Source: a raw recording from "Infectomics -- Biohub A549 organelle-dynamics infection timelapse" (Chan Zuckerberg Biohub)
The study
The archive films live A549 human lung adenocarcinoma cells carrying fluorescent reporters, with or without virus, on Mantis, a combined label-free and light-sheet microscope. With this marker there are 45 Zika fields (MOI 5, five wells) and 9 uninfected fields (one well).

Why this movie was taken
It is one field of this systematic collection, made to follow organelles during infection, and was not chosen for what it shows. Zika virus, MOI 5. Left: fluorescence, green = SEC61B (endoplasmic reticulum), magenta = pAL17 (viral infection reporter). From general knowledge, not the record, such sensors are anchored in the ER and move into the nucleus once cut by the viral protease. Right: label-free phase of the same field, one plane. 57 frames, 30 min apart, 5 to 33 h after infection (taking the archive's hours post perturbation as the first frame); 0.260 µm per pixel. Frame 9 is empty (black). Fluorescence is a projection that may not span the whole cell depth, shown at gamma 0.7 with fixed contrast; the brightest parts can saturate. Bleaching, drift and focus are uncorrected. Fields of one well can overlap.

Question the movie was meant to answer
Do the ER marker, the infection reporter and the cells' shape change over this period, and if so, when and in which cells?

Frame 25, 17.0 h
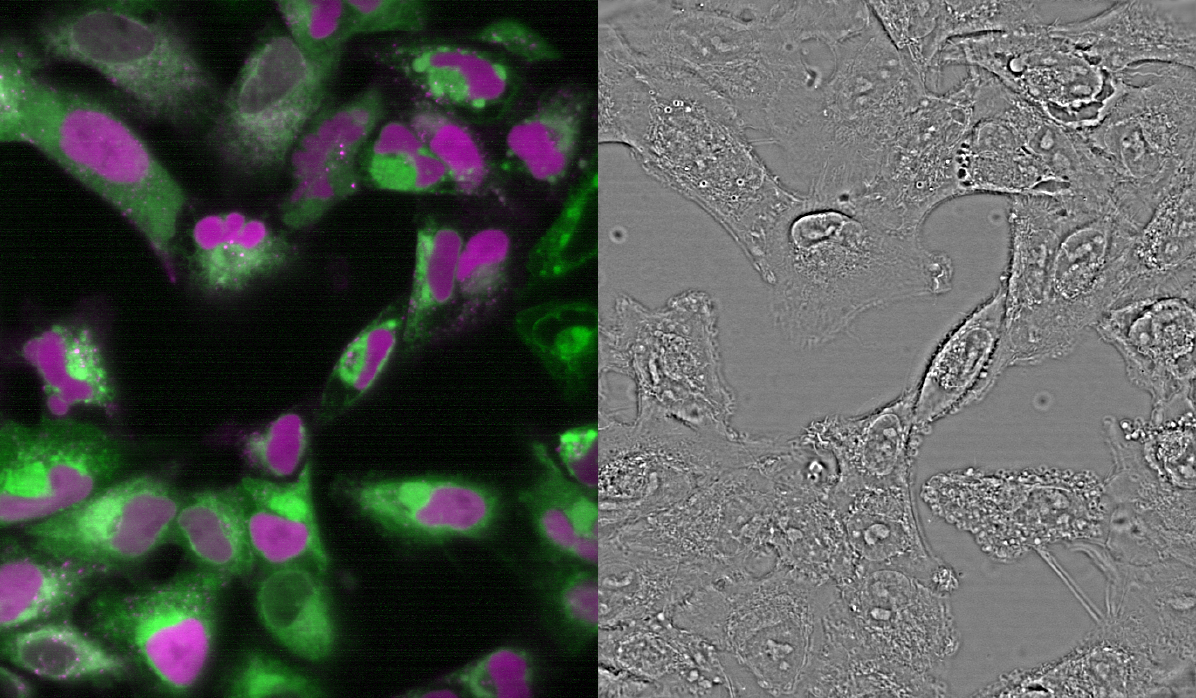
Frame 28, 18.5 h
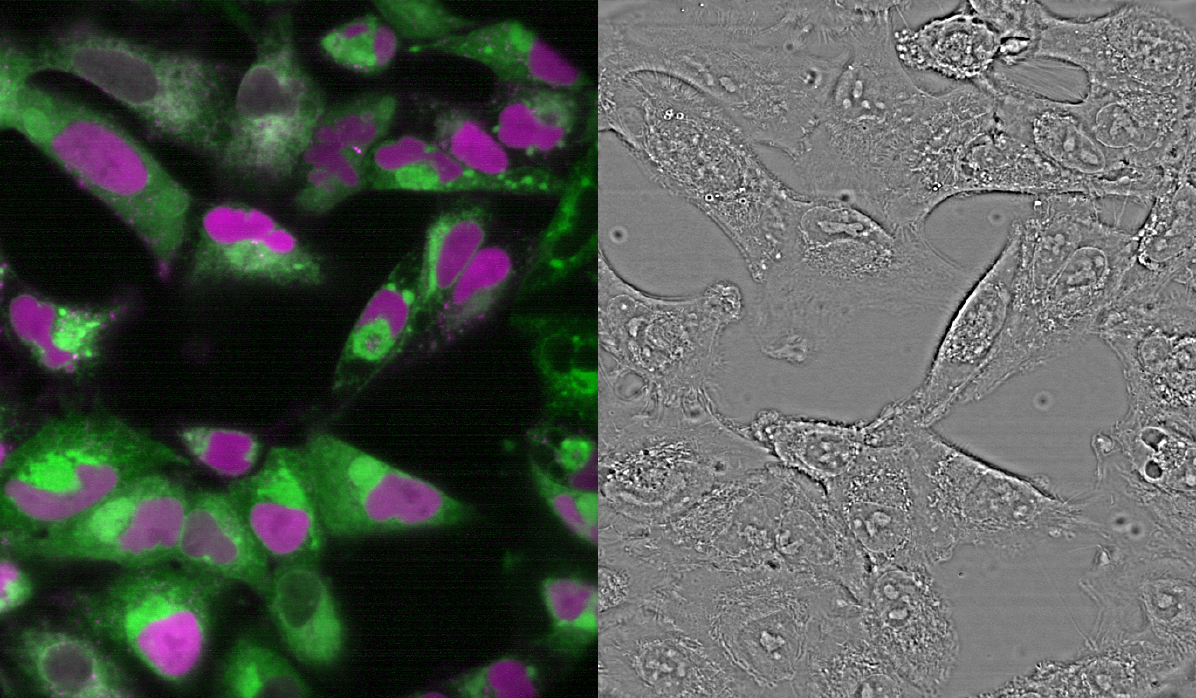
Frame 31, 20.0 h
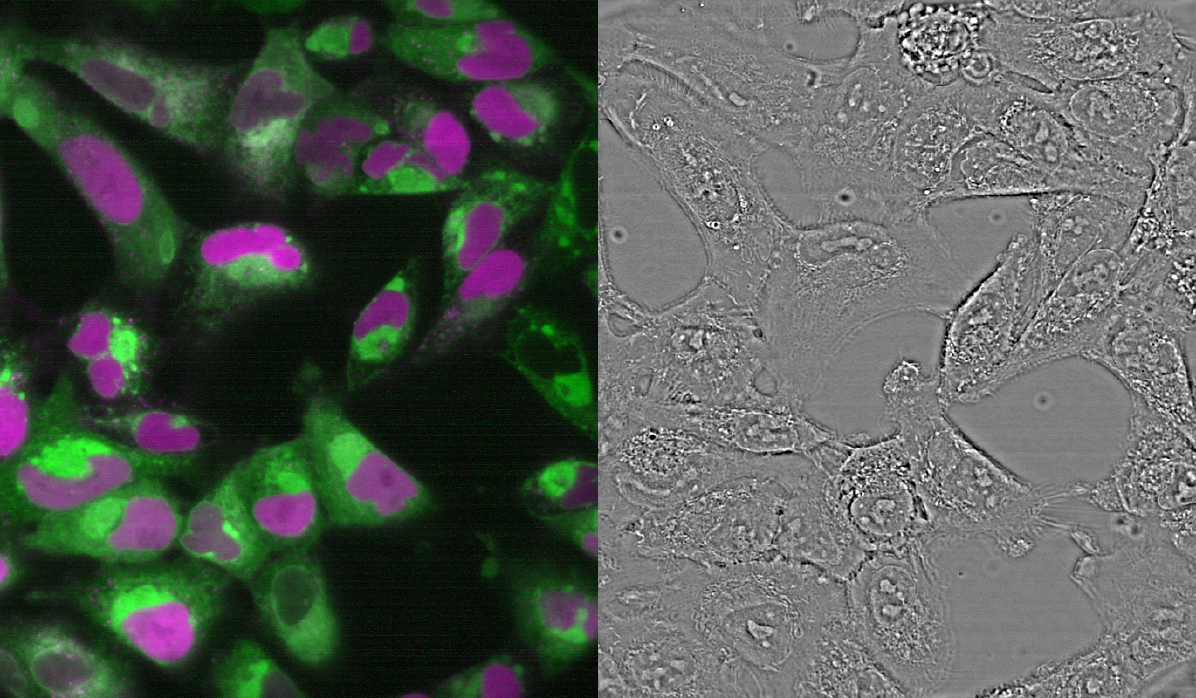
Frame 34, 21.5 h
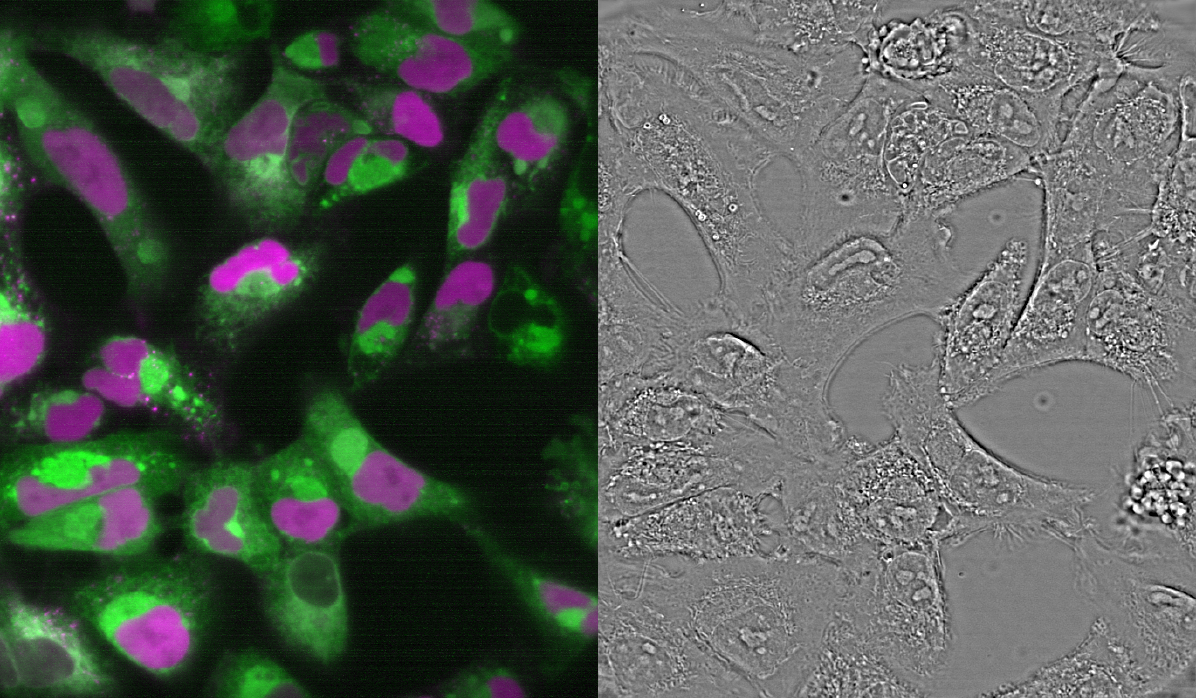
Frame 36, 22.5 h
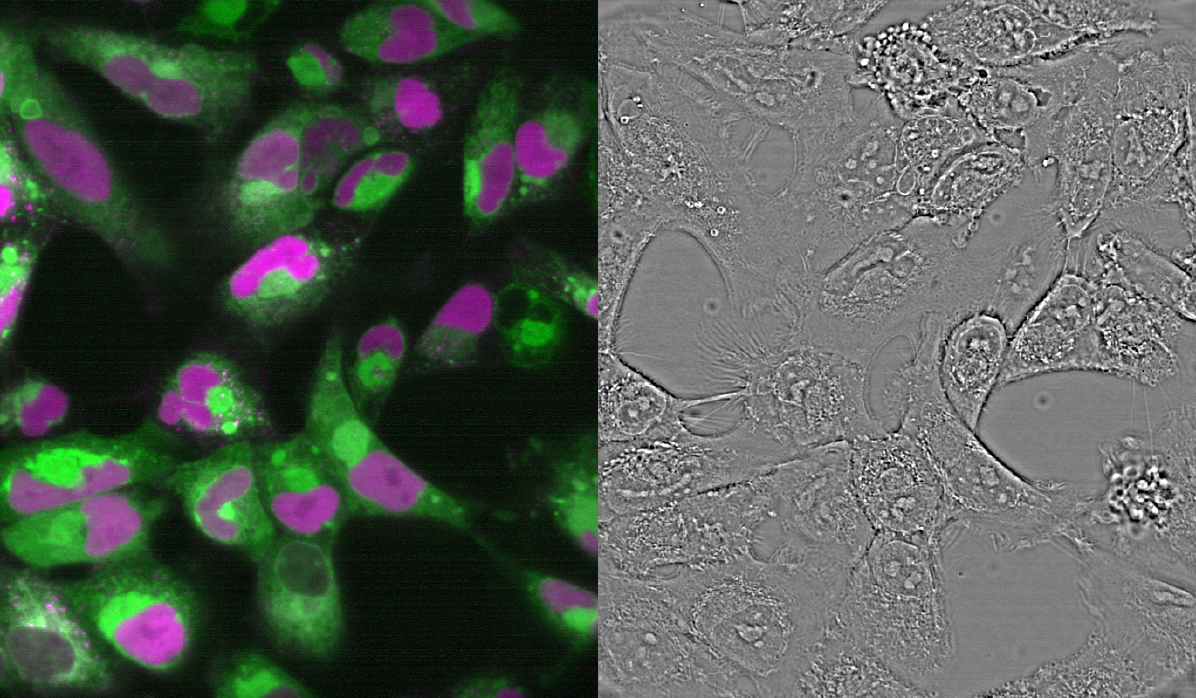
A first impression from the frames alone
A single interphase nucleus is progressively cleft by an ER body into two apparently separate pAL17-filled lobes, without mitosis. Seen: after division at 16 h this daughter has one oval nucleus. By 19-20 h a small, very bright SEC61B spot sits in a notch. The nucleus is C-shaped by 22.5 h, hourglass-shaped by 24 h, and from about 26.5 h two rounded lobes lie on either side of the SEC61B body until collapse at 32 h. The SEC61B nuclear rim also looks strong from about 20 to 25 h. No rounding or reporter mixing marks a second mitosis. This is the cleanest case in the movie because the nucleus started single; elsewhere lobing can be blamed on faulty segregation. Inference: a growing or contracting ER body, or centrosome and cytoskeletal forces focused at it, pinches the nucleus almost in two. A thin bridge outside the projection may remain. Flavivirus infection is known to remodel ER beside nuclei; near-complete nuclear splitting is not in the background.

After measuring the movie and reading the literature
Nucleus folds into two lobes around ER clump
In one Zika-infected cell a nucleus that was single after cell division bends around a bright clump of endoplasmic reticulum until it looks like two lobes, but one followed uninfected nucleus also went from one lobe to two and back without such a clump, so deep folding is more likely than virus-made splitting.

What cannot be tested comes first. The fluorescence is one projection that may miss part of the cell's depth, with no DNA, lamin, centrosome or viral stain. Projection can hide an out-of-plane bridge, and a bright ER body lying over the neck can make one nucleus look cut. Either could produce the 'two nuclei' appearance; neither could produce the gradual deepening of the cleft.

In one cell, the one named, the cleft is real. A cell divides at 15.5-16 h, and its right daughter rebuilds a single oval nucleus. That nucleus becomes notched, C-shaped and hourglass-shaped, solidity falling from 0.95 to 0.73, while a compact SEC61B body brightens in the notch from 20 h. No second division is seen before collapse at 32 h.

The claimed separation is weaker. Using reporter relative to ER, two objects appear from 24 h. Using reporter alone, it remains one object at all four thresholds in 8 of 10 frames from 24 to 28.5 h, and splits consistently only in three tested frames at 29.5-30.5 h. A continuous nucleus until about 28.5 h is therefore likelier, though spill-over between close lobes is not excluded. Late separation remains open.

Does the ER body do the cutting? Shallow two-sided notches precede the bright body. In an uninfected field one followed nucleus goes from C-shaped to two apparent lobes, back to one, to two again, then divides normally; a green-based mask repeats the later change, with no pixel at bright-body level, although a modest relative ER maximum exists. So the two-lobed look can arise without virus. This is one cell, so equal frequency is not shown. Against my reading, the control re-merged while the infected nucleus did not, and the reporter-alone measure could not be applied to the dim control.

Infection does add the ER body. Bright compact bodies are found in 16 of 20 infected field-frames from four wells and 0 of 10 uninfected field-frames from one well. Full splitting was not found in a second infected cell: in A4 one followed nucleus narrows and lobes during interphase, but stays one dumbbell-shaped object in 16 of 18 frames.

The best reading is a deep nuclear fold in which the ER condensate sits and which it may deepen or hold. Cause is untested. The nearest paper opened, PMC8699624, already reports concave 'bean-like' nuclei beside Zika's condensed ER. What is left is one live-followed extreme case, and the open question of whether the body makes a reversible fold lasting. There is no source paper.

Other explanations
1. ER body actively pinches the nucleus: about 30% that it contributes materially (may coexist with the best explanation), under 10% that it is sole cause. For: cleft deepens as the body enlarges (fr 31-37); bright bodies only in infected fields (16 of 20 against 0 of 10 field-frames). Against: two-sided notches precede it; in the A4 cell narrowing precedes the bright mass; 1 uninfected nucleus shows two lobes without one.
2. Centrosome or cytoskeletal force folds the nucleus and ER collects in the fold: about 40% as underlying driver. For: control nuclei indent facing bright perinuclear ER; Zika viroplasms are published as centred on the centrosome. Against: no centrosome or microtubule marker; untested.
3. Complete separation without mitosis: about 12%. For: reporter-alone splits in 3 of 3 tested frames at 29.5-30.5 h; neck near cytoplasm level. Against: reporter-alone single object at most thresholds to 28.5 h; single projection; ER body over the neck; cell collapses 1.5 h later.
4. Faulty segregation at the mitosis predisposes to lobing: about 15%. For: notching by 18 h, 2 h after division. Against: smooth oval at fr 24-26.
5. Missed mitosis, overlap of two cells, drift or focus: under 3%; followed in each frame.

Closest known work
NEAREST, opened at passages: PMC8699624. Zika in SNB19 cells: ER condenses beside the nucleus into a toroidal (60% at 24 h) or spherical (19%) viroplasm around the centrosome, and 'the nucleus is typically distorted into a concave bean-like shape adjacent to the viroplasm'; the text cites Figure 1 and Movie S1, not viewed. Same: ER condensate in a nuclear concavity within 24 h. Left as new: one live-followed nucleus in A549 going from single to two apparent lobes around the body.
PMC10754076 (opened at passages): live growth, merging and nuclear convergence of Zika ER clusters; under 50 µm² counted apart from main compartments of 50-300 µm². The present body would be of the small class. Differs: no nuclear cleaving in passages read.
PMC13517270 (opened at passages): NS3 alone makes a similar structure beside the nucleus; no splitting in passages read.
PMC5915449 (opened at passages): perinuclear Zika factories in Vero cells; no splitting in passages read.
PMC9640912 (opened at passages): ER marker with cleavable nuclear reporter; no splitting in passages read.
Not opened, abstracts only: PMC9377710 (bilobed nuclei by F-actin in frog extract), PMC5371643 (review of nuclear shapes), PMC4350100 (nuclear lobulation after telophase).

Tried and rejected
Ratio segmentation as proof of separation: rejected, since green over the neck lowers the ratio; reporter alone gives one object in most frames to 48. Neck profile as proof of a bridge: also rejected, since the search can pick reporter spilling from the lobes or in ER. Phase panel: nucleoli on both sides at fr 42-43, envelope too faint to show a bridge. Low-green segmentation of controls leaks into background in frames 19-20, 22 and 29-33; visual tracking there. Bright-body detector undercounts: it returns 0 for the main movie at frame 44, where the body in this cell is plain; at its looser setting it also finds 4-15 objects per uninfected frame, so only the bright class separates the conditions. A4 as a full replicate: withdrawn. Population count of bilobed nuclei: not attempted.

